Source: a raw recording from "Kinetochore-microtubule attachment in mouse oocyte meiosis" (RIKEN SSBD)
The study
The authors ask how the stability of kinetochore-microtubule attachments is regulated during meiosis I in mouse oocytes, looking at Aurora B/C kinases, PP2A-B56 phosphatase and the stretching of bivalents (paired homologous chromosomes).

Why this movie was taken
It is one recording from a set of oocytes expressing mNeonGreen-Nsl1, PP2A-B56ε-mNeonGreen or PP2A-B56ε-mNeonGreen-Nsl1. Nsl1 is a kinetochore protein, so the double fusion was presumably made to place the phosphatase at kinetochores and compare it with the other two. Which fusion this oocyte had is not recorded. Left panel: confocal fluorescence, maximum projection of 17 planes 1.5 µm apart, with the fusion in green and H2B-mCherry (chromosomes) in magenta. Right panel: transmitted light, middle plane only. Field 30 µm, 0.068 µm per pixel; 150 frames about 5 min apart, 0 to 744.5 min. The stage at the first frame is not recorded. Depth is lost in the projection; images are smoothed, with one fixed contrast per channel, so weak green may be mostly background. Bleaching is uncorrected. One frame is missing (black). Jumps of the whole field are probably re-centring. Nobody selected this recording, so it may be uneventful.

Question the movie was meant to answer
Where is the green fusion over time, and how do the chromosomes behave in an oocyte expressing it?

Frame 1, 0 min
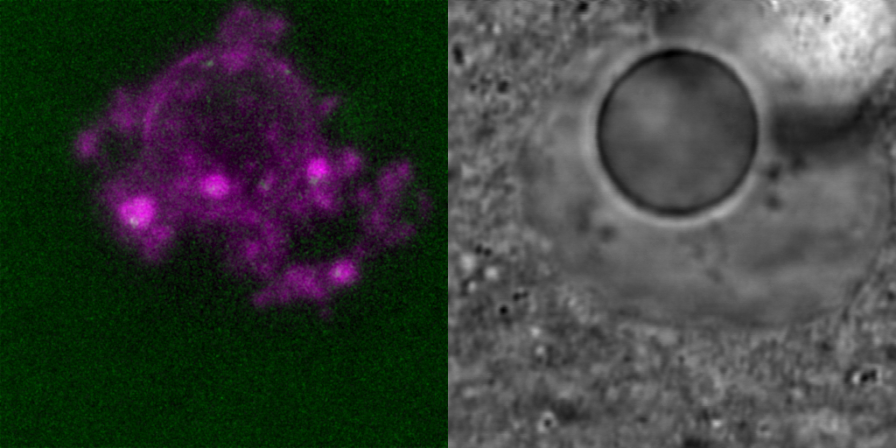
This is a fully grown mouse oocyte still in prophase I, its nucleus (the germinal vesicle) intact: transmitted light shows a smooth nucleoplasm with a large round nucleolus, set in granular cytoplasm. H2B-mCherry marks chromatin that is still decondensed, wrapping the nucleolus as a partial rim and trailing through the nucleoplasm in diffuse clumps. The few intense spots are probably chromocentres, where pericentromeric heterochromatin from several chromosomes clusters. Small mNeonGreen foci sit on or beside some of these, as expected if the fusion already marks centromeres, although they are faint. The weak haze is slightly stronger in the cytoplasm than in the nucleus, suggesting that much of the fusion is cytoplasmic, though background contributes.

Normally, once Cdk1 activity rises, the nuclear envelope breaks down, bivalents condense, and a spindle assembles without centrosomes. Aurora B/C phosphorylates kinetochore proteins and destabilizes microtubule attachments; PP2A-B56 opposes it. As bivalents biorient and stretch, attachments should stabilize before homologues separate and a polar body forms. Nsl1 belongs to the Mis12 complex, in the kinetochore layer that recruits microtubule binders, so fusing B56ε to it could hold phosphatase there and stabilize attachments, perhaps wrong ones too. Which fusion this oocyte carries is unknown, so its behaviour alone cannot settle that.

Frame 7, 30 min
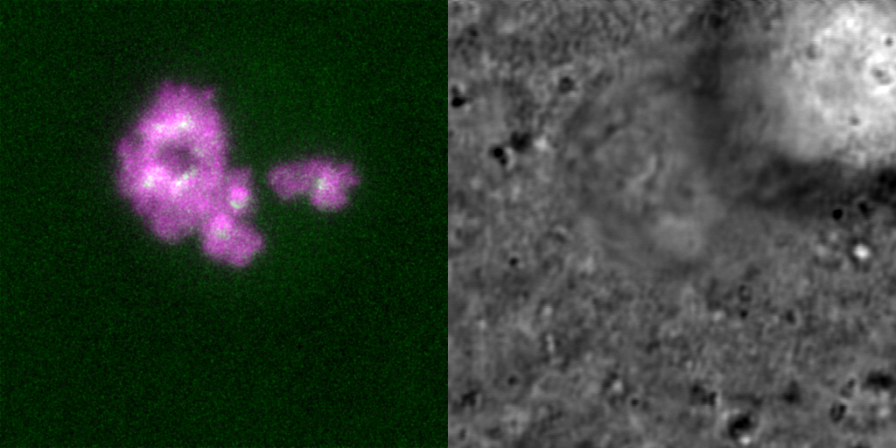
The oocyte leaves prophase arrest: its germinal vesicle breaks down between about 20 and 25 min, probably as Cdk1 activity crosses its threshold. Until 20 min the nucleus stays intact, but the fusion builds up at centromeres, its faint foci sharpening beside chromocentres and around the nucleolus. In somatic cells, Aurora B phosphorylation helps the Mis12 complex bind CENP-C, so kinetochores may be assembling; such early loading fits an Nsl1-containing fusion without proving it.

At 25 min the nuclear boundary blurs, the nucleolus shrinks and diffuse fusion floods the former nucleus, supporting the earlier view that much of it was cytoplasmic. It briefly exceeds the surrounding cytoplasm, perhaps because this space lacks organelles, then fades by 30 min.

By then the nucleolus has dispersed and the condensing chromosomes have contracted into a ring-like mass, with a smaller group apart. The paler cast over all chromatin could be bound fusion or H2B-mCherry bleed-through; brighter foci still mark centromeres.

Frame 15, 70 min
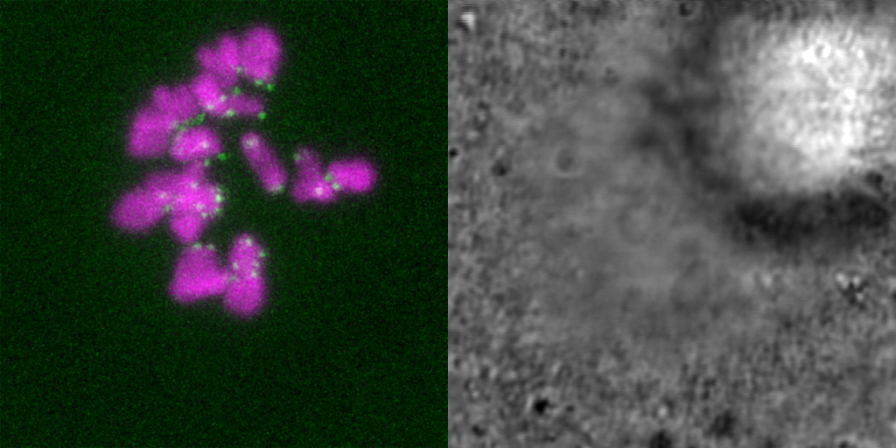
The bivalents condense, separate from one another and turn their kinetochores toward a common centre, as in early prometaphase I. The compact ring of 35 min loosens: by 50 to 55 min fusion foci gather along the side facing the detached group, some just beyond the chromatin edge, and by 65 to 70 min individual bivalents form an open arc, kinetochores mostly inward and arms outward. In other mouse oocytes, bivalents are carried onto the surface of a growing microtubule ball in this way; the expanding organelle-poor zone here fits one, though microtubules are unlabelled. One rod-shaped bivalent carries foci at both ends, probably homologous kinetochores drawn apart, but orientation alone cannot show stable biorientation.

The fusion is now confined to paired, sharp kinetochore dots, which suits Nsl1, although B56 also binds kinetochores on its own. The pale cast over chromatin faded while H2B-mCherry stayed strong, so bleed-through is now unlikely; transient chromatin-associated fusion is the better explanation.

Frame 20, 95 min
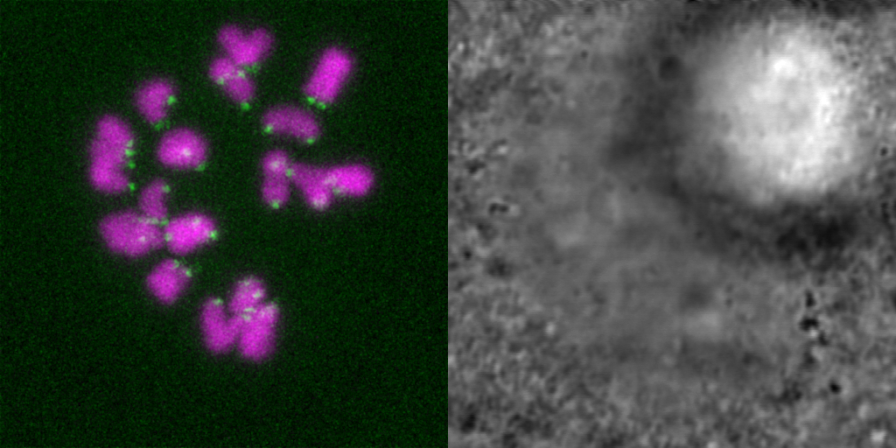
The bivalents finish separating and spread into an open ring, kinetochores facing inward and arms outward, so the oocyte is still in early prometaphase I with no metaphase plate. Most of this happens by about 80 to 85 min as clumps along the arc split into single bivalents; afterwards positions change only slightly. The growing microtubule ball inferred earlier would explain this: kinetochores engage its surface, probably mostly by lateral contacts, while chromokinesins push the arms outward.

One rod-shaped bivalent keeps its fusion foci together at its inner end, and another bows outward with foci at both ends turned inward; neither is aligned along an evident two-pole axis. The rod with foci at both ends becomes waisted by 85 min without clearly lengthening, so tilt or reshaping is as likely as stretching by bipolar tension.

The fusion stays at kinetochores, often just outside the chromatin edge, without a clear gain or loss. Its presence there has not prevented the bivalents from individualizing.

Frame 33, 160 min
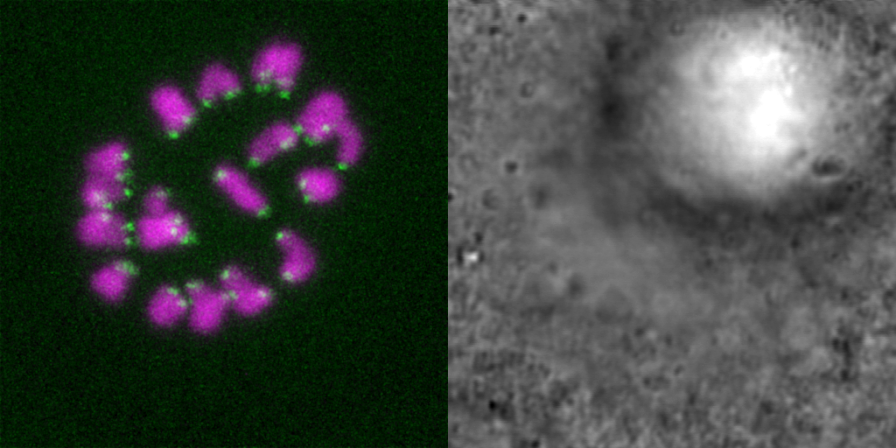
The bivalents finish redistributing into a nearly closed ring, 2¼ hours after nuclear breakdown, and the oocyte remains in prometaphase I without an edge-on metaphase plate. The crowded group at the ring's edge loosens from about 115 min, and one bivalent moves into the neighbouring gap, ending as a crescent with kinetochores at both tips. Most kinetochores still face inward and arms outward. In other mouse oocytes, a chromosome belt forms around the microtubule mass as it becomes bipolar; this ring could be that belt viewed end-on, or bivalents still on a ball, and the projection cannot separate these.

Two bivalents inside the ring separate between 150 and 160 min, and both are now rods with fusion foci at opposite ends. Opposing pulls on homologous kinetochores could produce this, but tilting into view would look similar, so stable biorientation is not shown. The fusion persists at kinetochores; if it delivers extra phosphatase, that has not frozen the bivalents in their early positions.

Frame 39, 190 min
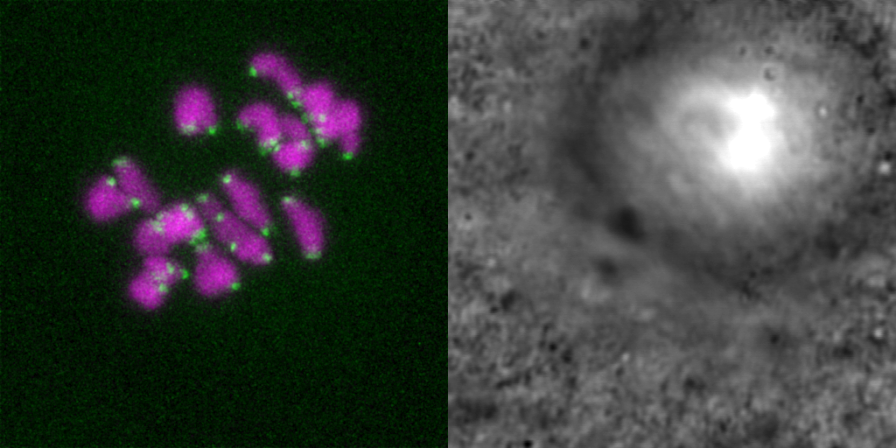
The bivalents now share an axis, suggesting that the microtubule mass is becoming bipolar, about 2¾ hours after nuclear breakdown. From about 170 min the open ring narrows into a loose, uneven band, and several bivalents lie across it as parallel rods with kinetochore foci at opposite ends. A belt rotating toward edge-on would also narrow, but turning alone would not readily explain the reshaping of individual bivalents: the former crescent straightens by 185 min as its foci move from roughly 3 to 4 µm apart. Pulling on homologous kinetochores from opposite poles is the likely cause, although tilt may contribute and attachment stability remains untested.

Biorientation is incomplete. One bivalent stays off the band with both sets of kinetochores on its near side, and overlapping groups remain at both ends of the band, so this is still prometaphase. The fusion persists at kinetochores without a clear change, compatible with ongoing reorientation.

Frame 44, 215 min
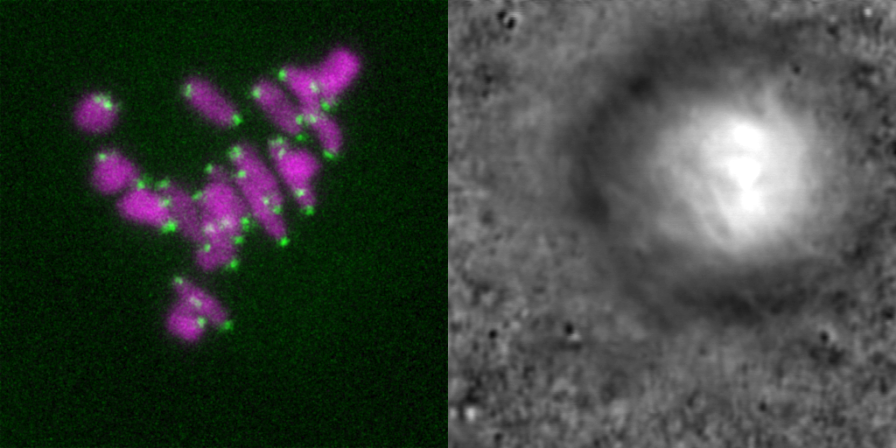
The bivalents keep reorienting on an increasingly bipolar spindle, but congression is uneven and the oocyte is still in prometaphase I, just over three hours after nuclear breakdown. The bivalent that lay off the band at 190 min moves in, kinetochores leading, reaches the band by about 205 min and overlaps the central group by 215 min. A curved neighbour straightens between 205 and 215 min into a rod, its kinetochore foci almost 4 µm apart along the shared axis. Opposing pulls on homologous kinetochores would explain this.

Traffic runs the other way too: one bivalent leaves a group at the band's edge after 205 min and ends farther toward one presumed pole, with its foci together on one side. It may be mono-oriented and pulled poleward, although depth is lost. The fusion stays at kinetochores without a clear change, and these movements show that not every chromosome is locked in place.

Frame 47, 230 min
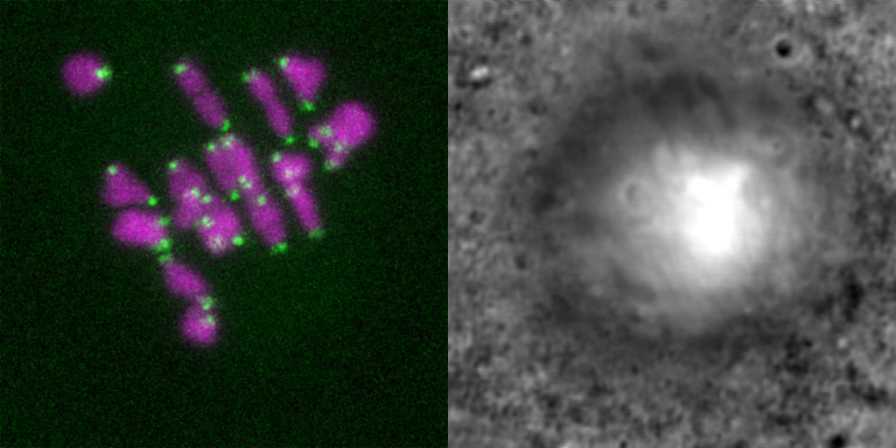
The spindle holds its bipolar axis but does not align every chromosome, and some scatter farther along it, so about 3 h 25 min after nuclear breakdown the oocyte is still in prometaphase I. The bivalent that left the band earlier keeps moving poleward, its distance from its former neighbours growing steadily from about 4 to 8 µm. Its kinetochore foci stay together and turn to face the spindle's midline. This strengthens the case for mono-orientation, with both homologues probably pulled toward one pole from the spindle's flank.

Elsewhere crowding eases: the cluster at the far end of the band opens, and the detached pair on the opposite pole side stretches into an end-to-end chain whose nearer member reaches the band. Many bivalents remain parallel rods with foci at both ends, so well-oriented and misplaced chromosomes coexist. The fusion stays at kinetochores of both, without an obvious difference. Unresolved attachment errors or a normal delay could explain this; the fusion's contribution is untested.

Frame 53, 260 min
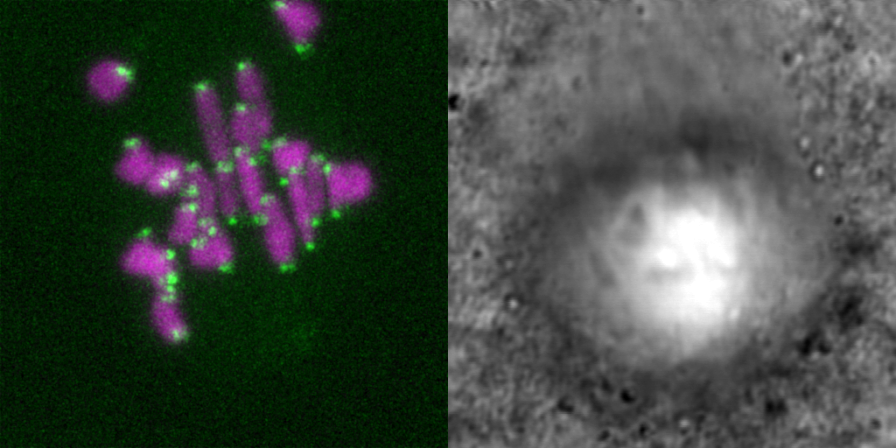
The spindle draws more bivalents into the band, yet others drift poleward or reorient outside it, so nearly 4 h after nuclear breakdown this is still prometaphase I. Two rods at one edge of the band slide into its middle by 260 min, and a flank group separates to reveal a slender bivalent with kinetochore foci at opposite ends.

On the other side, the detached bivalent at the chain's end faces the band with paired foci until about 250 min, then turns. By 260 min it is elongated with foci at both ends, which suggests one homologue has exchanged its attachment, although depth is lost. Such error correction argues against universally locked attachments.

Opposing this, one bivalent moves from about 3 to 7 µm from its neighbour despite foci at both ends, perhaps through unbalanced pulling. The earlier mono-oriented outlier stops moving poleward.

The fusion stays at kinetochores. A very faint patch near one presumed pole, visible by 250 min, could be fusion carried along microtubules.

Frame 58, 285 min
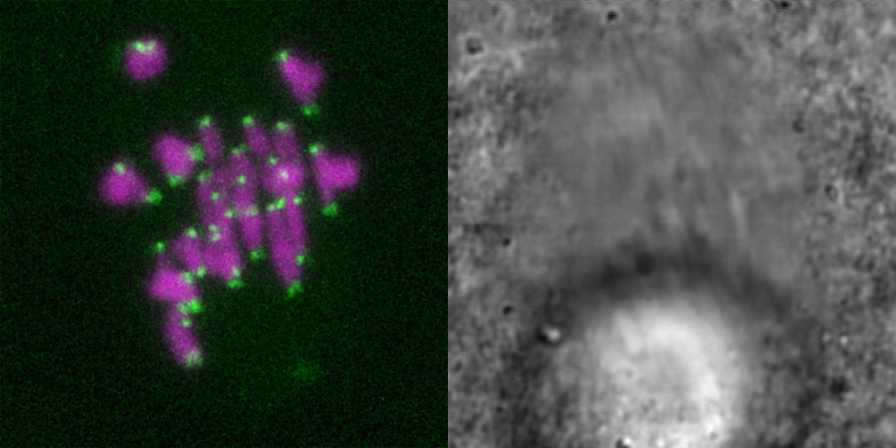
The spindle now gathers most bivalents into a tighter band, but about 4 h 20 min after nuclear breakdown it still leaves several outside, so prometaphase I continues. The central rods slide along one another until their ends are more nearly level. The bivalent with kinetochores at both ends that had drifted poleward now returns, moving about 4 µm closer to the bivalent on the band's flank, mostly after 275 min. This fits opposing attachments correcting an imbalance of forces. The flank bivalent's kinetochores spread from about 3 to 4 µm along the axis while its arms bulge outward.

The mono-oriented outlier behaves differently: it shifts inward and by 280 min its paired kinetochores face the nearby pole, strengthening that reading. Two other bivalents separate yet stay off the band.

The fusion persists on all kinetochores, aligned or not, so its presence alone does not predict alignment. The faint patch near the opposite pole also persists, favouring a real polar structure. The rounded body beside the spindle in transmitted light moves independently of the chromosomes and now shows a sharp rim, so it is probably a droplet in the oocyte, perhaps injection oil.

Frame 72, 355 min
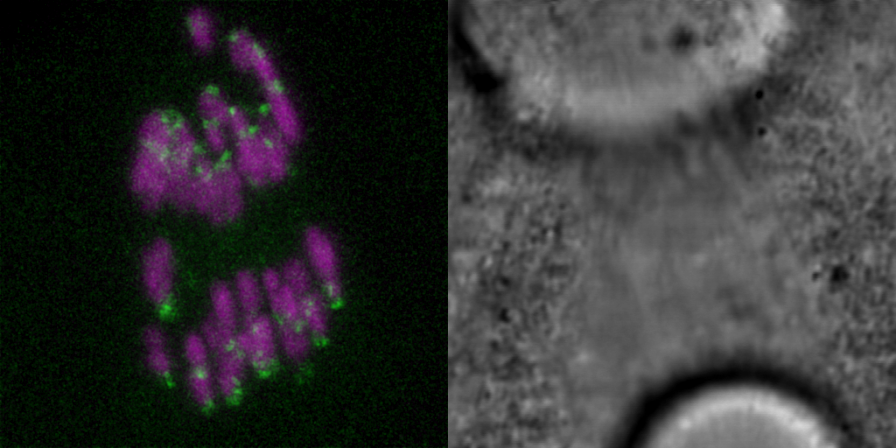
The oocyte enters anaphase I between 345 and 355 min, about 5½ h after nuclear breakdown. Until then the band keeps tightening: the bivalent off its far edge joins by 310 min. The mono-oriented outlier rotates its paired kinetochores toward the band and, from about 310 to 345 min, closes from roughly 11 to 6 µm from the other unaligned bivalent, probably after gaining attachments toward the opposite pole. From 315 min a second faint fusion patch lies on the other side of the plate, 22 to 25 µm from the first, so a little fusion probably collects at both spindle poles.

Two bivalents are still off the plate at 345 min, so anaphase begins without complete alignment. In mouse oocytes, meiosis I can proceed despite rare misaligned bivalents (PMC3898714); extra kinetochore phosphatase, if present, could also help silence the checkpoint.

By 355 min homologues form two sets about 11 µm apart, presumably through separase cleaving arm cohesin. In one set kinetochores lead and arms trail. The other is crowded, with a separate chromosome farther poleward, so equal segregation cannot be confirmed. A rounded bulge, bright-rimmed in transmitted light, now overlaps that outlying chromosome, probably the cortex beginning to protrude as a polar body. The fusion remains at kinetochores.

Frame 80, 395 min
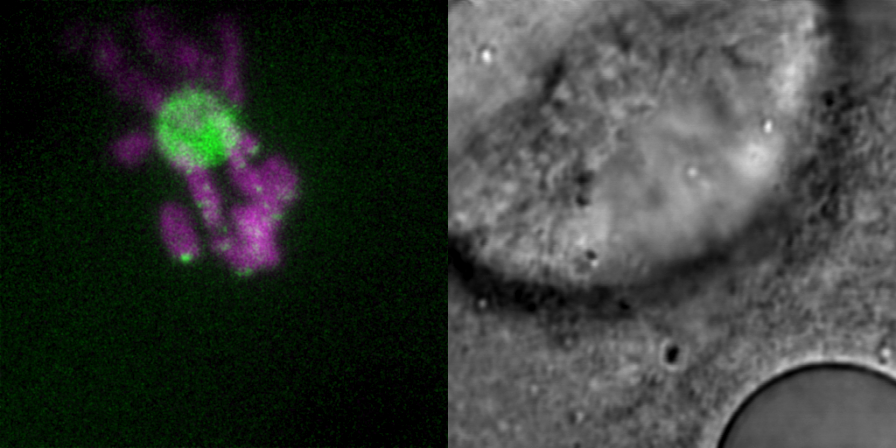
The oocyte completes anaphase I and cleaves asymmetrically, with one chromosome set apparently entering the first polar body. At 360 min both sets are parallel rods, kinetochores leading and arms trailing, so the crowded set was moving normally, though an outlier stays ahead. Equal segregation remains unconfirmed.

The fusion abruptly gains a second site: a broken band across the spindle midzone, about 14 µm wide at 360 min. A membrane boundary reaches the same plane by 365 min, with the outer set inside the bulge beyond it. The band compacts into a bright plate about 8 µm wide by 370 min and about 5.5 µm by 395 min, probably because the cytokinetic ring squeezes midzone microtubules into a midbody. The plate then appears round, suggesting that it tilts face-on as the polar body swings in depth, which could also dim the outer chromosomes.

In other cells, KIF4A and PP2A-B56 act together at the anaphase central spindle (PMC7108865), whereas an inner kinetochore-bridge protein such as Nsl1 would not be expected there. This favours a B56ε-containing fusion, without distinguishing the two. Kinetochore foci persist, and the retained chromosomes begin clustering.

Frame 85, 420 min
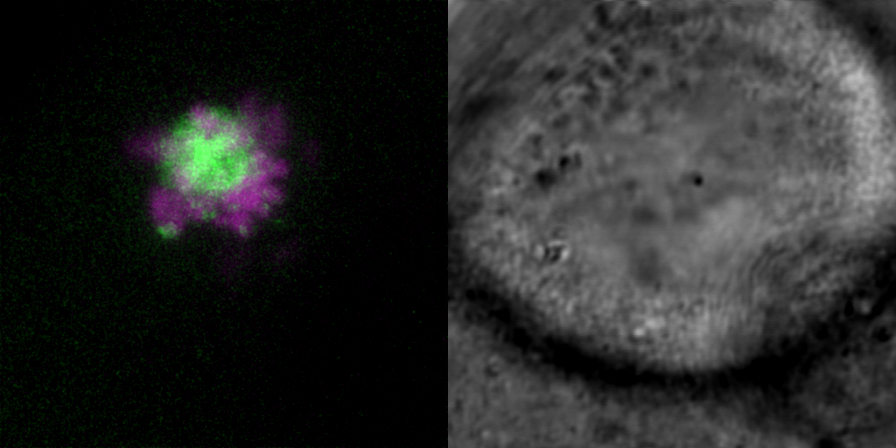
The two daughters, oocyte and first polar body, remain joined by the midzone while the whole assembly swings toward the viewing axis, continuing the tilt inferred at 395 min. From 400 to 420 min both chromosome sets draw in around the plate. The nearer set's reach from the plate's centre shrinks from roughly 10 to 5 µm, and the outer set shortens too, while the plate stays round. Both sets shortening together fits foreshortening better than a return to the midzone. The apparent clustering at 395 min may therefore have been partly tilt. Meanwhile a membrane outline fills out to some 25 µm across, probably the polar body coming into view end-on.

The fusion remains on the midzone plate, still about 5.5 to 6 µm wide, so no further constriction is evident and abscission cannot be judged. It also persists at the kinetochore of a peripheral chromosome. The haze drops by 415 min, more likely from a change in sampled depth than from loss of fusion.

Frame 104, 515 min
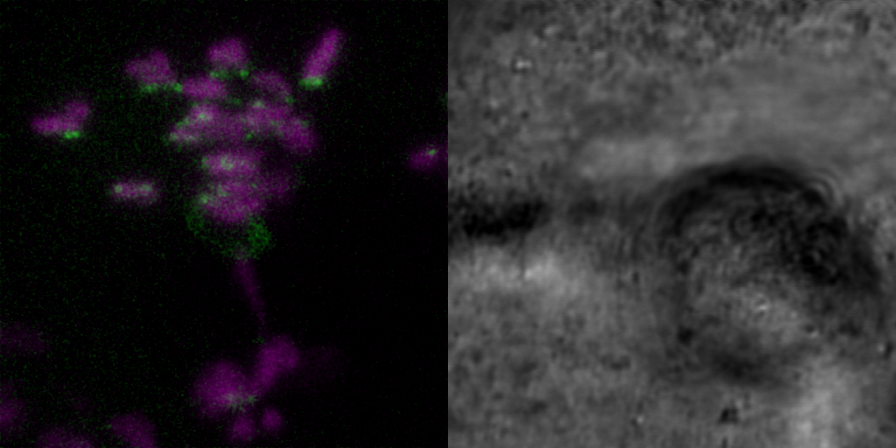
The oocyte seems to pass straight into meiosis II: its chromosomes stay condensed and, by about 470 to 485 min, spread into single chromosomes, many with paired fusion foci, probably sister kinetochores. As the assembly tilts back into view some apparent spread is geometric, but members also separate from one another. By 515 min most crowd into a column beside the midbody, while several outliers keep kinetochores inward. This resembles prometaphase II, with no clear plate.

Cytokinesis advances too. From 425 min membrane folds radiate from near the midzone plate, as a closing furrow would draw them. The plate's fusion concentrates into a core at one side that shrinks from about 4 µm at 425 min to 3 µm at 435 min and under 2 µm by 450 min, and vanishes by 465 min, leaving a faint hollow shell about 6 µm wide. The core may have disassembled or left the imaged depth. In mouse oocytes a midbody cap forms in early telophase I but disappears by late telophase, while midbody ring protein remains (PMC10654508). The shell, still present at 515 min, is therefore more probably a midbody remnant than that cap, though neither is marked here.

At 510 and 515 min a fusion-free H2B-mCherry thread about 5 µm long leads from it toward the other set, possibly a chromatin bridge; abscission remains unproven.

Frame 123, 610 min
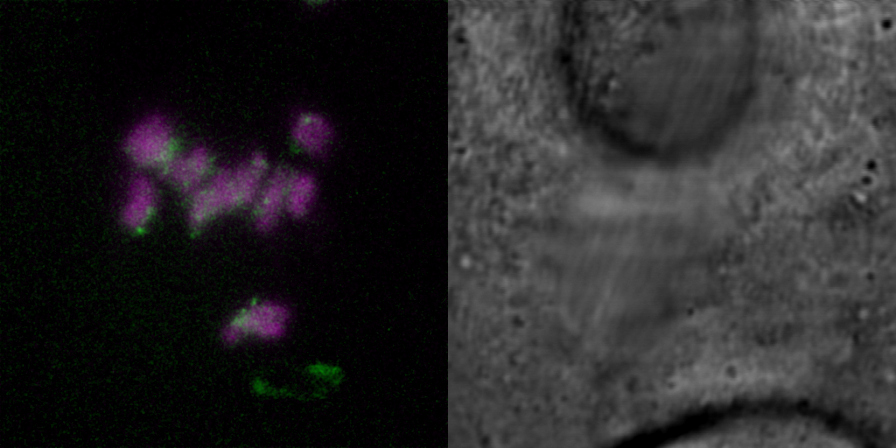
The oocyte builds a bipolar meiosis II spindle and gathers most chromosomes into an uneven metaphase II-like plate, about 4¼ h after anaphase I began, strengthening the earlier reading of direct MII entry. From about 525 min transmitted light reveals a smooth, tapering, faintly striated zone lying across the chromosome column, so a spindle probably already spans it. The column splits into two groups by 560 min, then compacts into a band about 14 µm wide, which the striations still cross steeply at 610 min. Spindle and band turn together, probably with some tilt.

Alignment is incomplete. One outlier reaches the column's edge by about 560 min, and another approaches from the opposite side and seems to join the plate by 595 min. Two chromosomes nearer the midbody draw together, or overlap in projection, but stay about 8 µm away; another lingers beyond the opposite side.

The fusion persists at kinetochores without appearing at a new midzone, so there is no sign of anaphase II. Its shell is clear again from 560 min, about 6 µm wide and beside a curved boundary by 610 min, supporting a midbody remnant held at the cortex. The chromatin thread is no longer visible, but the polar body set has also left view, so abscission remains unresolved.

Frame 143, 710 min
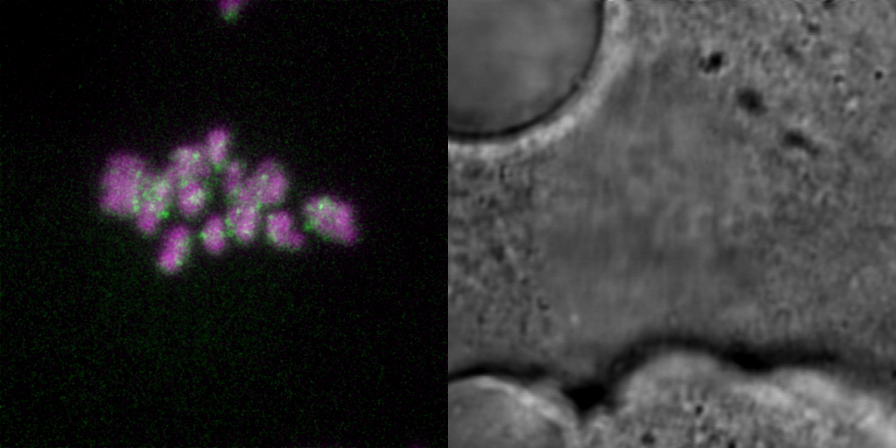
The meiosis II spindle recovers two of its misplaced chromosomes but fails to keep a tight plate, so about 6 h after anaphase I began the oocyte is metaphase II-like with incomplete alignment. The pair near the midbody moves in from about 8 µm between 610 and 645 min. It then stays at the band's edge, kinetochores facing inward and arms outward, consistent with kinetochore-led congression.

Meanwhile the band splits into uneven groups, then by 710 min loosens into staggered single chromosomes. Striations still cross it, so the spindle persists; tilt or weak alignment could explain the spread. A chromosome beyond the opposite side comes back into view from 695 min, some 12 µm away, probably the one that lingered there before.

The fusion remains at kinetochores with no new midzone, so anaphase II has not begun, as expected if cytostatic factor holds arrest. The midbody shell moves farther from the chromosomes and has left view by about 690 min. Dim H2B-mCherry bodies beyond the cell boundary from 635 min are probably polar body chromosomes; abscission remains unresolved.

